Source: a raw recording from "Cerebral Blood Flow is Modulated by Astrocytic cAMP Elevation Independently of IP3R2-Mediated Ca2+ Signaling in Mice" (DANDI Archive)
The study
The authors express bPAC, a bacterial enzyme that makes cAMP under blue light, in mouse cortical astrocytes, and ask whether raised astrocyte cAMP changes vessel diameter and whether that needs calcium release through IP3R2. Astrocyte cAMP, astrocyte calcium or labelled plasma is imaged in awake or anaesthetised mice.

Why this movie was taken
It is one of many recordings, from the control group compared with bPAC mice. A female C57BL/6j mouse, about 10 weeks old and awake, receives blue light from 14.2 to 15.2 s; an even flash then is light leaking into the camera. Somatosensory cortex is viewed from above with a one-photon macroscope. Left: fluorescence of a red astrocyte calcium indicator, brighter when calcium rises; vessels are dark and single cells are not resolved. Right: smoothed change from the first 14 s (mid-grey none, white brighter, black dimmer; range ±22%). Blood volume, movement and bleaching also alter brightness; neither motion nor bleaching was corrected. The clip runs 0 to 89.4 s, 150 frames, each averaging three raw frames taken at 5 Hz (0.6 s per frame). It is an excerpt (raw frames 255-704 of 1600), reduced in size and possibly rotated or mirrored. Scale not recorded; it may be uneventful.

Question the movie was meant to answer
In a control mouse, does the astrocyte calcium signal or the appearance of the vessels change around the blue-light pulse, and if so when and where?

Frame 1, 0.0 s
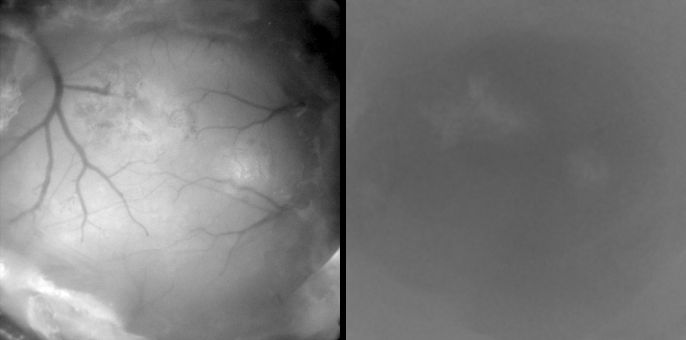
Astrocytes tile this awake mouse's somatosensory cortex, wrapping synapses with fine processes and vessels with endfeet. In other work, their calcium rises largely when Gq-coupled receptors, such as those for noradrenaline released during arousal, open IP3R2 stores, and gap junctions couple neighbouring cells. The calcium indicator reports this as a pooled glow from many cells. Haemoglobin absorbs light, so the pial vessels stand out as dark trees that taper as they branch across the cortex; arteries and veins cannot be told apart with confidence here. Because the control mouse should lack bPAC, the coming blue pulse should not make cAMP in its astrocytes, so any response would reflect light itself, arousal or spontaneous activity.

Before the pulse, the cortex is not at its own 14 s average: most of the exposed tissue sits several percent below it, while the surrounding margin is closer to baseline. Astrocyte calcium is therefore probably in a low phase that will rise later in the baseline, although a larger blood volume absorbing more light could also dim the cortex. Two patches dip less, matching the mottled area beside the large vessel's side branch and a bright spot among the opposite branches. Their tissue, or material above it, probably adds fluorescence that does not follow calcium.

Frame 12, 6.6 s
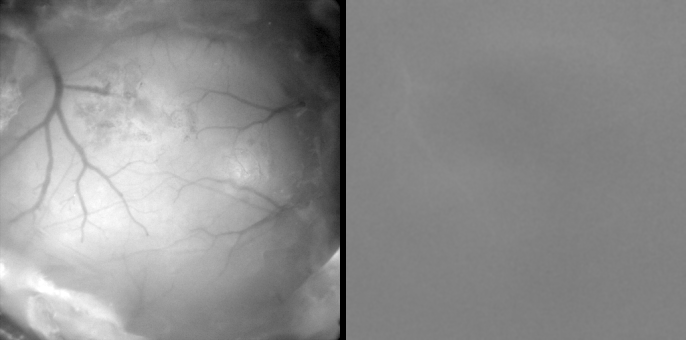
Astrocytes across the exposed cortex probably raise their calcium together, well before the blue pulse, so this event cannot be a response to it. The signal stays about 6% below its average until 4.2 s, then climbs quickly, reaching about -2% at 5.4 s and just above baseline at 6.6 s. Such a nearly synchronous rise fits noradrenaline released widely during arousal better than a wave passing from cell to cell, although no behaviour is shown; noradrenergic axons are known to act together across the dorsal cortex (PMC10238096). Tissue between the two vessel trees lags by only about 0.1-0.2 s.

Blood probably moves first. At 4.8 s the large vessel and its branches brighten more than the tissue beside them, and the darkest part of the margin gains as much in that one frame as the vessels do, then slows while the cortex keeps climbing. Brief loss of absorbing blood could do this: in other awake mice, large draining veins lose haemoglobin at the onset of running, before the cortex fills (PMC11931294). The brain shows almost no sideways shift, so movement does not explain it. The large trunk may look slightly narrower, but only by a few percent. The two patches fade as their surroundings catch up, supporting a less calcium-dependent glow there.

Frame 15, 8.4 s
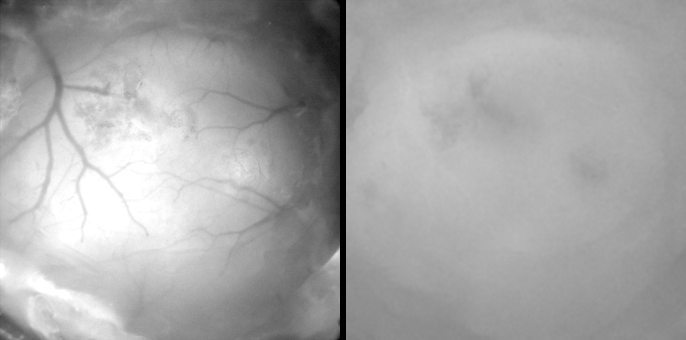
Astrocytes across the exposed cortex probably enter a second, larger step of calcium release, still about 6 s before the blue pulse. The signal creeps just above baseline until 7.2 s, then rises to about +4 to 5% at 7.8 s and +8 to 10% at 8.4 s. Nearly all the tissue climbs together, with no travelling front, which again fits a widespread signal such as noradrenaline acting on many astrocytes at once. Tissue beside the large trunk gains most, reaching about +11%, while tissue between the trees now keeps pace with the average. In other work, IP3R2 release builds over seconds in this way.

The two patches rise about three-quarters as much as the cortex, supporting the idea that a part of their glow does not follow calcium. The margin gains several percent, mostly in the first frame, so scattered light, illumination or blood leaving superficial vessels probably contributes.

The large vessel and its branches again outpace nearby tissue at 7.8 s and keep most of that lead at 8.4 s. Its trunk looks about 5% narrower than at the start, while the image barely shifts, so slight constriction or emptying with less absorbing blood is likely. That order suits a large draining vein, which loses blood early in running, better than a pial artery, which dilates (PMC11931294, PMC4181491).

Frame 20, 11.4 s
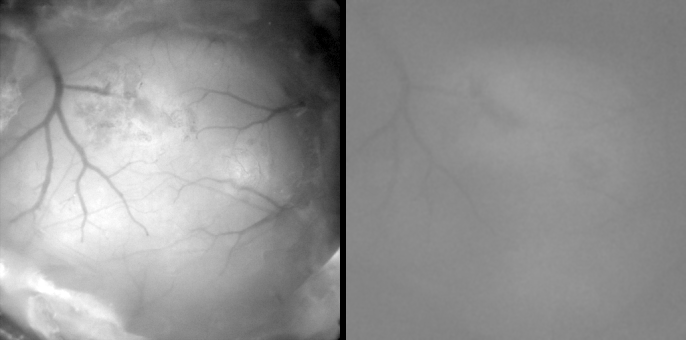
Astrocyte calcium probably peaks and begins to fall back, still before the blue pulse. The signal reaches about +10% on average at 9.0 s, higher beside the large trunk, and holds near +9 to 10% until 10.2 s. It then falls quickly, to about +6% at 10.8 s and +2 to 3% at 11.4 s. Calcium being pumped back into stores could explain this, but so steep a fall may also include more blood absorbing light.

The large vessel and its branches support that addition: they turn darker than nearby tissue from 9.6 s and stand out most at 11.4 s, reversing their earlier lighter look. The trunk only regains its starting width, so refilling, or denser absorbing blood, fits better than dilation beyond the resting size. The opposite trees darken earlier, most at about 10.2 s while the tissue is still bright, as expected if they simply share less of its calcium signal.

Tissue beside the large trunk falls first, and tissue around the mottled patch holds its peak longest and stays brightest. The two patches' cores fade as their surroundings drop, as expected if their glow follows calcium less.

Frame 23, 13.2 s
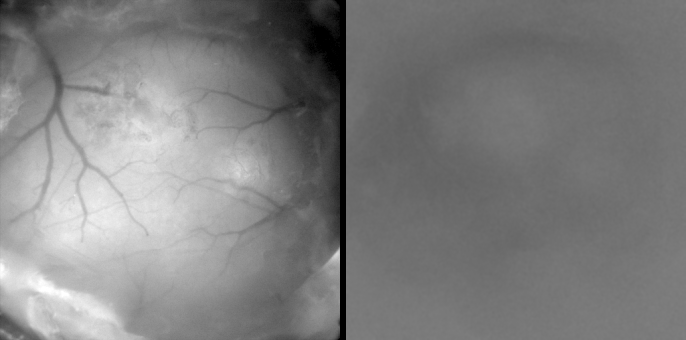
Astrocyte calcium probably keeps falling across the exposed cortex, back toward the low phase seen at the start and still a second before the blue pulse. The signal drops steadily from about +2% at 11.4 s to baseline at 12.0 s, then to roughly -3 to -4% at 13.2 s. Calcium clearance fits this, with more absorbing blood possibly adding to the dimming.

The pial trees lose their extra darkness by 12.6 s, as nearby tissue dims to match them. Blood in the large vessels may be easing back, or blood volume may be rising in the capillary bed; neither can be confirmed, and no calibre change is evident.

Tissue around the large vessel's trunk and along the upper rim falls furthest. The mottled patch and, more faintly, the second patch now dip less than their surroundings, as at 0 s, supporting a partly calcium-independent glow. The pulse will therefore land on a falling signal, so continued dimming alone would not show a light response.

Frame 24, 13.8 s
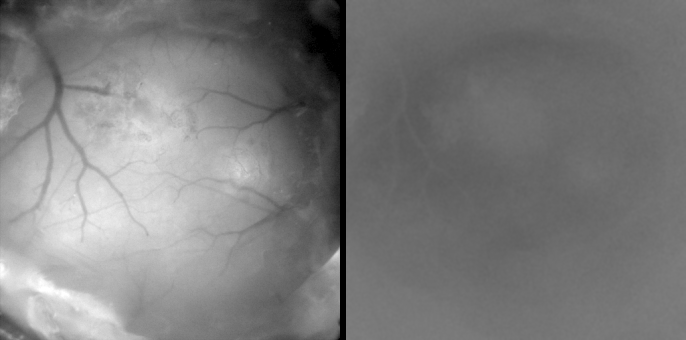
Astrocyte calcium probably continues to decline across the exposed cortex, but more slowly: the signal slips only another percent, to about -4%, or -6% beside the large trunk, close to the low phase at the start. This is essentially the last view before the blue pulse, with no flash yet evident, so the whole rise and fall belongs to spontaneous activity, probably arousal.

The large vessel and its branches now stand out slightly lighter than the tissue beside them, completing a swing from extra dark at 11.4 s through nearly blended in at 12.6 s. The tissue dims further while the vessels dim less, so they may be holding less absorbing blood or simply following the tissue signal less. The trunk has its starting width, so there is no sign of constriction, and the image has not shifted. The opposite trees show no clear counterpart.

The mottled patch and the second patch still dip less than their surroundings.

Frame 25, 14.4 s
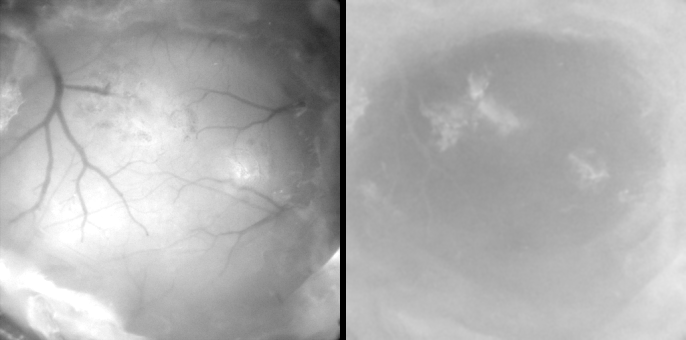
Astrocyte calcium cannot be read now: blue light reaches the cortex, and within one frame the exposed tissue jumps from about -5% to +6%, with still larger gains in the margin. The spontaneous rise took several seconds, so this abrupt, field-wide step fits light leaking into the camera, not calcium release.

The leak is not perfectly even, and its pattern reflects the tissue. Cortex gains least, probably because haemoglobin absorbs blue light strongly, while the margin scatters more back. The dim rim also gains more in relative terms from the same added light. The mottled patch and the bright spot turn sharply lighter, with ragged outlines. Because both already glow, an even addition would change them little; they probably reflect blue light or autofluoresce, as collagen-rich or scarred material over the cortex might. That supports their partly calcium-independent glow.

The pial trees show no evident calibre change; faint lightening along the large vessel persists. Any astrocyte response must be judged after the light ends.

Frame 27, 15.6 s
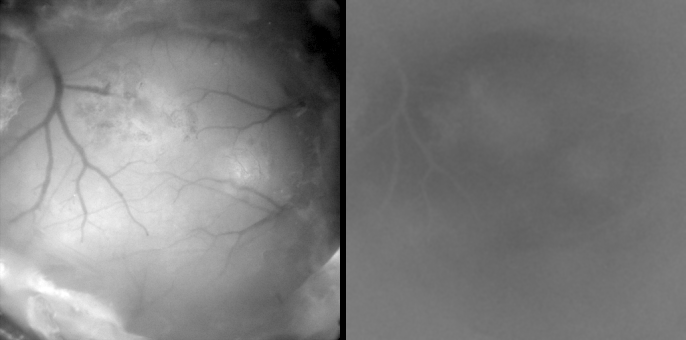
Astrocyte calcium is readable again now that the light is off, and it sits about where it was just before the pulse: roughly -4% across the exposed cortex, less in the margin. The astrocytes therefore show no detectable immediate response, although a slower one could still follow. The glow at 15.0 s, lower than at 14.4 s, fits a frame that averages lit and unlit moments, not calcium falling in steps.

The large vessel and its branches stand out lighter than the tissue somewhat more clearly than at 13.8 s, and the opposite trees now show faint light lines too. The opposite trees tend to look light when the tissue is low, so they probably share less of its calcium signal; the large tree may also hold slightly less absorbing blood. Because this contrast began before the pulse, it cannot be credited to light. Blue light can itself dilate arterioles, but not veins, in mice without any light-sensitive protein (PMC5290324); that would darken arteries, and no darkening or widening appears yet.

The two patches lose their sharp, ragged glow and return to a diffuse, smaller dip, supporting the idea that they reflected blue light or autofluoresced.

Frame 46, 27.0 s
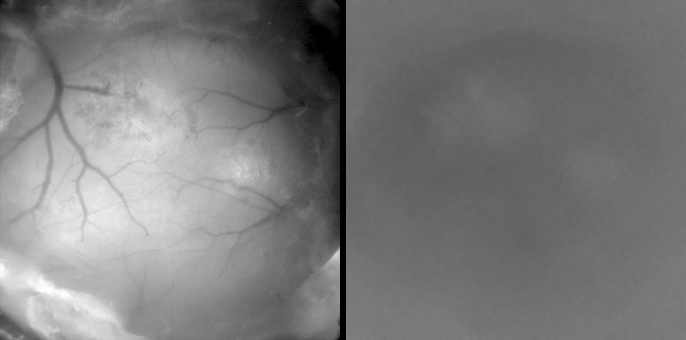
Astrocytes across the exposed cortex probably go through another, smaller calcium rise and fall, starting almost 5 s after the light ended. The signal stays near -4 to -5% through 19.8 s, climbs to -3% at 20.4 s and just above baseline at 21.6 s, and shows no spreading front. It is near baseline until 23.4 s, about -3% by 25.2 s and -4% by 27.0 s, after a brief small lift at 25.8 s. A larger rise came before the pulse, so recurring arousal explains this one at least as well as a delayed light response; blood volume may also contribute.

The large pial tree leads again. Its faint light contrast is gone by 16.8-19.2 s while the tissue stays low, which counts against its merely sharing less of the calcium signal. It then lights up sharply at 20.4-21.0 s, at the onset of the rise, with its trunk perhaps 2-4% narrower and no image shift. It blends in near the peak and turns slightly dark from 22.2 s. This repeats the pre-pulse order and fits a brief loss of absorbing blood followed by refilling, as in large veins at the onset of running (PMC11931294). The opposite trees stay faintly light while the tissue is low, as expected if they carry less of its signal.

The two patches again dip less than their surroundings by 27.0 s.

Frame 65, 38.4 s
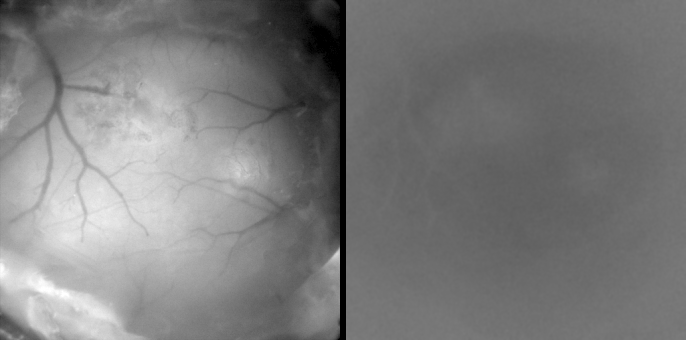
Astrocytes across the exposed cortex stay in a low-calcium phase, with no third rise and no sign of a delayed light response. Their signal sinks slightly, from about -4% at 27.0 s to -6% at 30.6 s, then recovers to about -3 to -4% by 34.8 s and stays near -4% to 38.4 s. This slow drift of about 2% is much smaller than the earlier spontaneous rise, and blood volume or bleaching could account for some of it.

The large pial vessel and its branches change more distinctly. They lighten faintly at 28.8-30.6 s, stand out most clearly along the tree at 34.8 s, blend in at 36.6 s and faintly return at 38.4 s. Slow spontaneous changes in the amount of absorbing blood are a plausible guess. The brain does not shift sideways with them, and vessel width does not change consistently, so they need not involve much constriction. Because this contrast recurs without a large calcium swing, it need not be a sequel to one.

The two patches stand out most when the tissue is lowest, as before.

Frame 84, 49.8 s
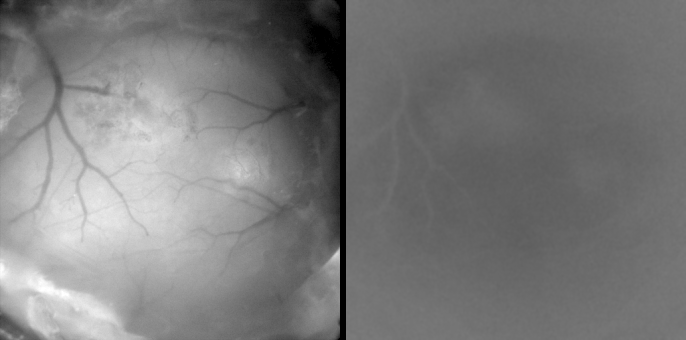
The large pial tree keeps gaining and losing absorbing blood while the astrocytes stay in their low-calcium phase, still with no delayed light response. The tree's light contrast is weak at 40.2 s, clear at 41.4-42.0 s, gone at 43.2 s, clear again at 44.4 s, weak from 46.8 s, nearly gone at 48.6-49.2 s and strong again at 49.8 s. The lightenings therefore recur irregularly, from about 3 to 6 s apart, too fast and uneven to be read as the slow 0.1 Hz rhythm of pial arteries. Small, repeated arousals or body movements that squeeze blood from large vessels are a guess.

Branches running in different directions lighten together and the brain barely shifts, so less absorbing blood fits better than movement, although no calibre change is resolved. The opposite trees show little counterpart, so the two systems probably differ in vessel type or depth.

Tissue dips to about -6% at 40.8 s and again at 43.2 s, then recovers to about -4% before slipping to -5% at 49.2 s. From frame to frame it tends to brighten and dim with the tree, most clearly at 43.2 and 49.2 s, so part of these small tissue changes is probably blood volume rather than astrocyte calcium.

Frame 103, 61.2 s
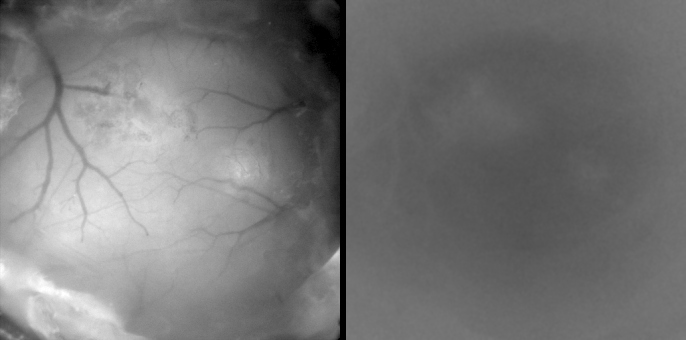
Astrocytes across the exposed cortex stay in their low-calcium phase and sink a little further, still without a delayed light response. After a brief lift to about -3% at 50.4 s, when the large tree is also at its lightest, their signal drifts down to roughly -6 to -7% by 54.6 s and stays near there to 61.2 s, deepest in the central tissue, with a smaller loss in the margin. So slow and broad a decline fits lower resting calcium or more capillary blood, but uncorrected bleaching could produce much of it. The two patches dim less and so stand out more, again consistent with a partly calcium-independent glow.

The large pial tree keeps fluctuating faster than this drift: its light contrast vanishes at 51.6 s, returns at 52.8 s, weakens at 54.0 s, is clear at 55.2-57.0 s, fades by 58.2 s and returns more weakly from 58.8 s, fading a little by 61.2 s. Small tissue changes tend to follow the same timing, so brief exchanges of blood, probably with small arousals, remain the likeliest cause. The brain shows no matching shift and the vessels no consistent calibre change.

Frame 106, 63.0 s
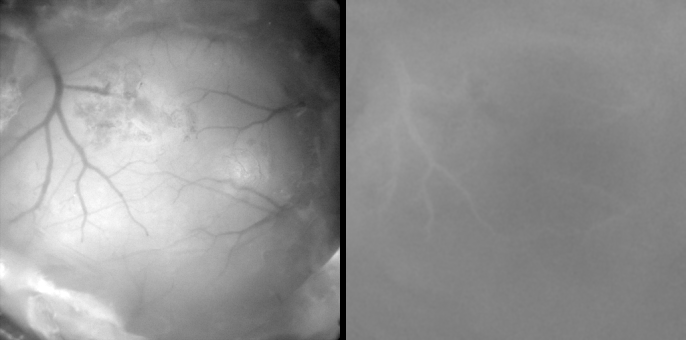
Astrocytes across the exposed cortex probably begin a third calcium rise, about 47 s after the pulse. The signal creeps from about -6% to -5% at 61.8 s, then climbs faster, to roughly -3% at 62.4 s and +1% at 63.0 s. Tissue beside the large trunk leads, already at +4%, while the centre between the vessel trees lags by about 0.3 s. That nearly synchronous course resembles the pre-pulse event, so recurring arousal, with widespread noradrenaline release, explains it better than a light response. The darkest part of the margin brightens first, by about 2% at 61.8 s when the cortex has gained less than 1%, so blood leaving superficial vessels, or scattered light, probably comes before calcium.

The large pial tree lightens progressively and is sharply outlined by 63.0 s, as it was early in the first rise, and its trunk looks a few percent narrower. The opposite trees also lighten slightly at 61.8 s, although the tissue is already rising. Constriction or emptying with less absorbing blood is therefore plausible in both, and the brain shifts too little to account for it. Small dark marks appear in place near the mottled patch as its core begins to lag behind the surrounding tissue.

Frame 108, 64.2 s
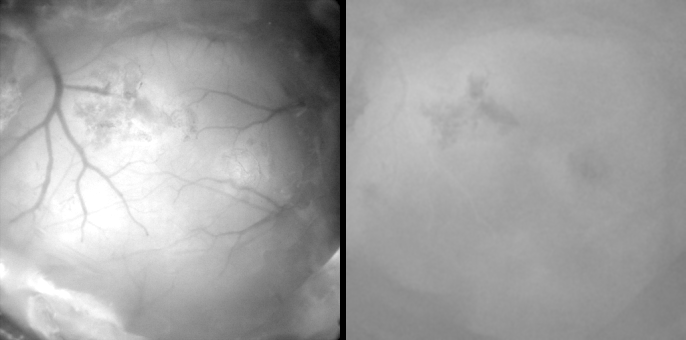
Astrocytes across the exposed cortex probably release still more calcium, carrying the third rise to roughly +5% at 63.6 s and +7% at 64.2 s, highest beside the large trunk at about +11%. From the low phase this takes only about 2.5 s. The centre between the vessel trees partly catches up, so it joins late rather than failing to respond. Strong, widespread arousal remains the likeliest driver; the margin's smaller gain still allows some scattered light.

The large pial tree stays clearly light at 63.6 s and loses much of that contrast only by 64.2 s, when the tissue has nearly overtaken it. Its trunk looks about 6% narrower than at the start of the clip, so constriction or partial emptying is more likely than a change in tissue signal alone. The opposite trees fade over the same frames, as they do whenever the tissue brightens.

The two patches' cores now lag clearly, and their outlines deepen in place into the marks first seen at 63.0 s, as expected from a weaker, partly calcium-independent signal.

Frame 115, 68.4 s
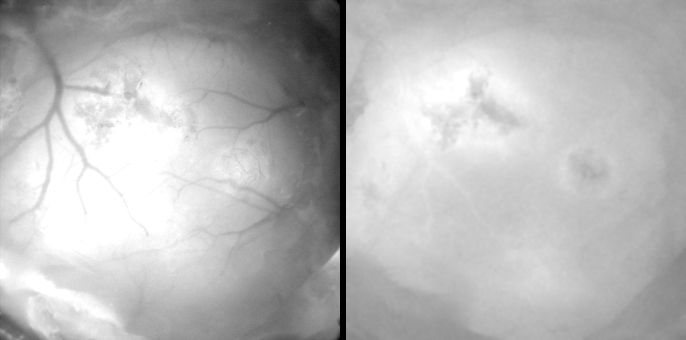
Astrocytes probably release calcium in a second, larger step, making this third event the strongest so far. The signal first slips from about +7% at 64.8 s to +4% at 66.0-66.6 s, then climbs to about +6% at 67.2 s, +11% at 67.8 s and +13 to 16% at 68.4 s, near +20% beside the large trunk and around the mottled patch. A dip between two steps recalls the pause in the pre-pulse event. Renewed arousal is a likely cause; a brief blood-volume increase could have produced part of the dip.

The centre between the vessel trees gains least. The two patches' cores gain less than the brightened tissue around them, so their outlines sharpen.

The large pial tree is almost blended in until 66.0 s, lightens sharply at 67.2 s just as the second step begins, and keeps its light branches to 68.4 s while bright tissue swallows its trunk. The trunk again looks about 5-6% narrower than at the start of the clip. Brief constriction or emptying early in each step fits this, and the brain shifts by far too little to explain it. At over 50 s after the pulse, nothing ties this to light.

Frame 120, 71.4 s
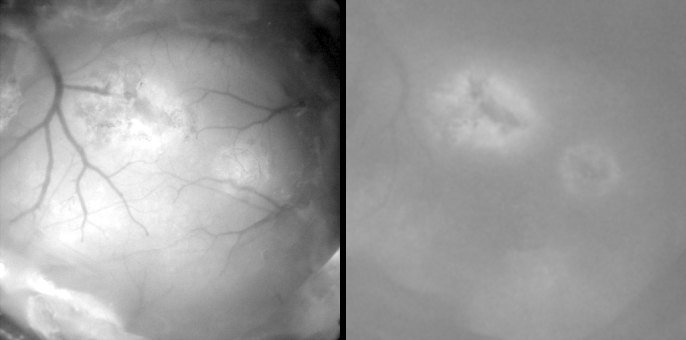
Astrocyte calcium probably peaks and then falls quickly across the exposed cortex, ending the strongest spontaneous event so far. The signal tops out at 69.0-69.6 s, at roughly +16 to 18% in much of the tissue and beyond the +22% limit around the mottled patch and large tree. It then drops to about +15% at 70.2 s, +10% at 70.8 s and +5% at 71.4 s. So steep a fall suggests that more absorbing blood adds to calcium clearance.

The large pial tree supports this: its light branches fade into the bright tissue by 69.6-70.2 s, then its trunk and branches turn darker than nearby tissue at 70.8-71.4 s, as after the pre-pulse peak. The trunk only regains about its resting width, so refilling after the earlier narrowing, with more absorbing blood, fits better than dilation beyond rest.

Tissue around the mottled patch's cores is late to fall and stays near +10%, with a weaker ring at the second patch, while the cores themselves are dimmer. Surrounding astrocytes may express more indicator or clear calcium more slowly. The cores may be damaged or overlaid tissue; indicator virus injected at these two spots could leave such cores ringed by strong expression, but the background does not say so.

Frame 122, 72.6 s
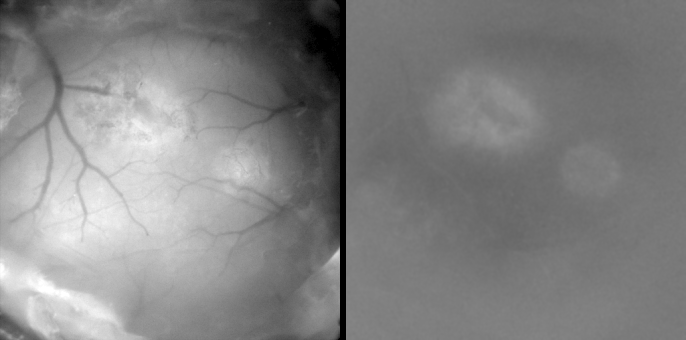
Astrocyte calcium probably continues its fast fall across the exposed cortex, with capillary blood perhaps still adding to the dimming. The signal drops from about +5% at 71.4 s to near +1% at 72.0 s and roughly -2 to -3% at 72.6 s, lowest in the centre between the vessel trees, which also lagged on the rises. The margin falls less.

The large pial tree loses its extra darkness as the tissue catches up: its trunk is only faintly dark at 72.0 s and nearly blended in by 72.6 s. This repeats the order after the pre-pulse peak, with about 3 s from peak to blending. The trunk keeps about its resting width throughout, so absorbing blood easing back, or the tissue dimming to match the vessel, explains it without dilation.

Tissue around the mottled patch's core now falls even faster than the cortex, from about +10% to +1%, so its earlier brightness was a larger and slightly delayed response rather than calcium held up for long. The cores fall less, so the second patch's ring fills into an even disc, supporting their weaker calcium dependence.

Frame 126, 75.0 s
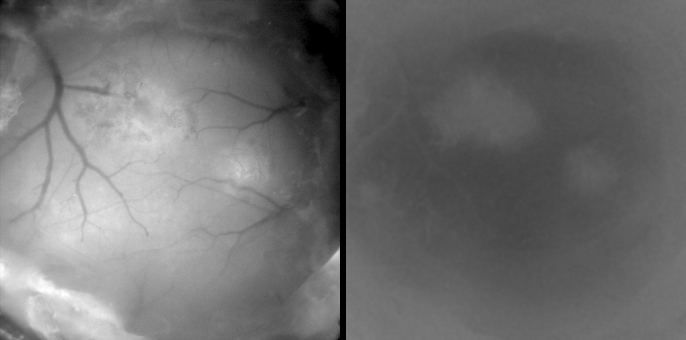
Astrocytes across the exposed cortex probably sink back into a low-calcium phase and then below it, as the third event ends in an undershoot. The signal falls from about -2% at 72.6 s to roughly -5% at 73.8 s and -8% at 75.0 s, deepest in the centre between the vessel trees at about -9%. This is slower than the drop just after the peak, yet it passes the -6 to -7% seen before the rise. Calcium clearance could explain much of the fall, but the overshoot may reflect more capillary blood or accumulated bleaching. The margin loses several percent too, so scattered light or illumination may also contribute.

The large pial tree's branches swing to faintly light, most clearly at 73.8 s, and weaken by 75.0 s, as after the pre-pulse event. The trunk is at its full resting width, so this lightening involves no constriction; vessels dimming less than the tissue around them explain it best. The opposite trees lighten steadily as the tissue sinks, in the same way.

The mottled patch's core blends with its surroundings by 73.8 s, as expected if the core varies less with calcium.

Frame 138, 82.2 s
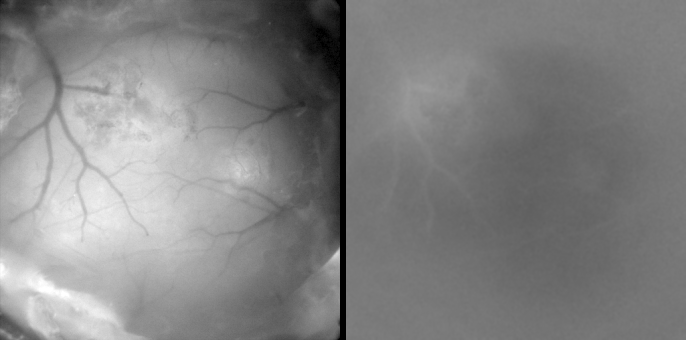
Astrocytes around the large tree's trunk probably begin a fourth calcium rise, about 65 s after the pulse and so most likely spontaneous. The central tissue first stays near -9 to -10% until 79.8 s, prolonging the undershoot. Tissue beside the trunk drifts up to about -5% at 78.0 s and back to -7%, blending with that side of the mottled patch. From 80.4 s the signal lifts broadly, and by 82.2 s it reaches about +2 to 3% around the trunk but only -4 to -5% in the centre. This is the most uneven onset so far. Local differences in receptor drive, indicator level or blood volume could explain it as well as spread between cells. The mottled patch's core lags again and now looks darker than its surroundings.

The large tree's branches are light at 76.2 s and fade by 78.6-79.2 s. At 80.4 s the whole tree stands out sharply, the opposite trees lighten a little and the darkest margin jumps by about 3%, while the central tissue has gained less than 1%. This repeats the earlier order with blood leading tissue, and the trunk again looks a few percent narrower. Brief constriction or emptying is likely, as the brain shows no matching shift.

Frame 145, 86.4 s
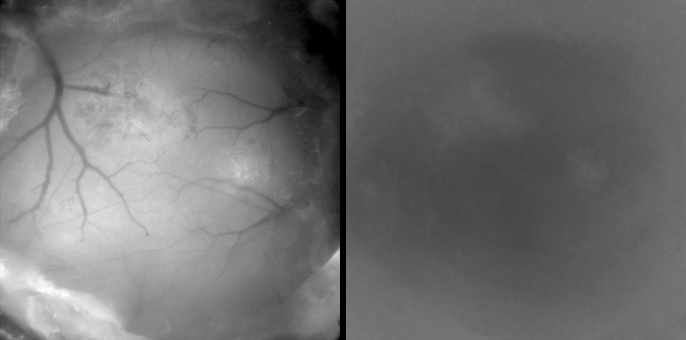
Astrocytes around the large tree's trunk probably fail to sustain the fourth calcium rise, which peaks at 82.2-82.8 s and reverses without the second step of the pre-pulse and third events. Tissue beside the trunk stays near +3% until 82.8 s, then falls to about baseline at 83.4 s and -1% at 84.0 s. The centre lifts only to about -4% before sinking to roughly -9% by 86.4 s, close to the undershoot after the third event. Arousal may have been weaker, or astrocytes may respond less for a while after a strong event; the largest peak was only 13 s earlier, but one example cannot show this. Blood volume and bleaching may deepen the final dip.

The large tree's light contrast fades by 83.4 s, and its trunk turns briefly, faintly dark at 83.4-84.0 s before blending in. This weakly repeats the earlier order. The trunk stays no wider than at rest, so some refilling with absorbing blood is plausible, but dilation is not seen.

The mottled patch's core shifts from darker than its surroundings to lighter, again varying less than the tissue.

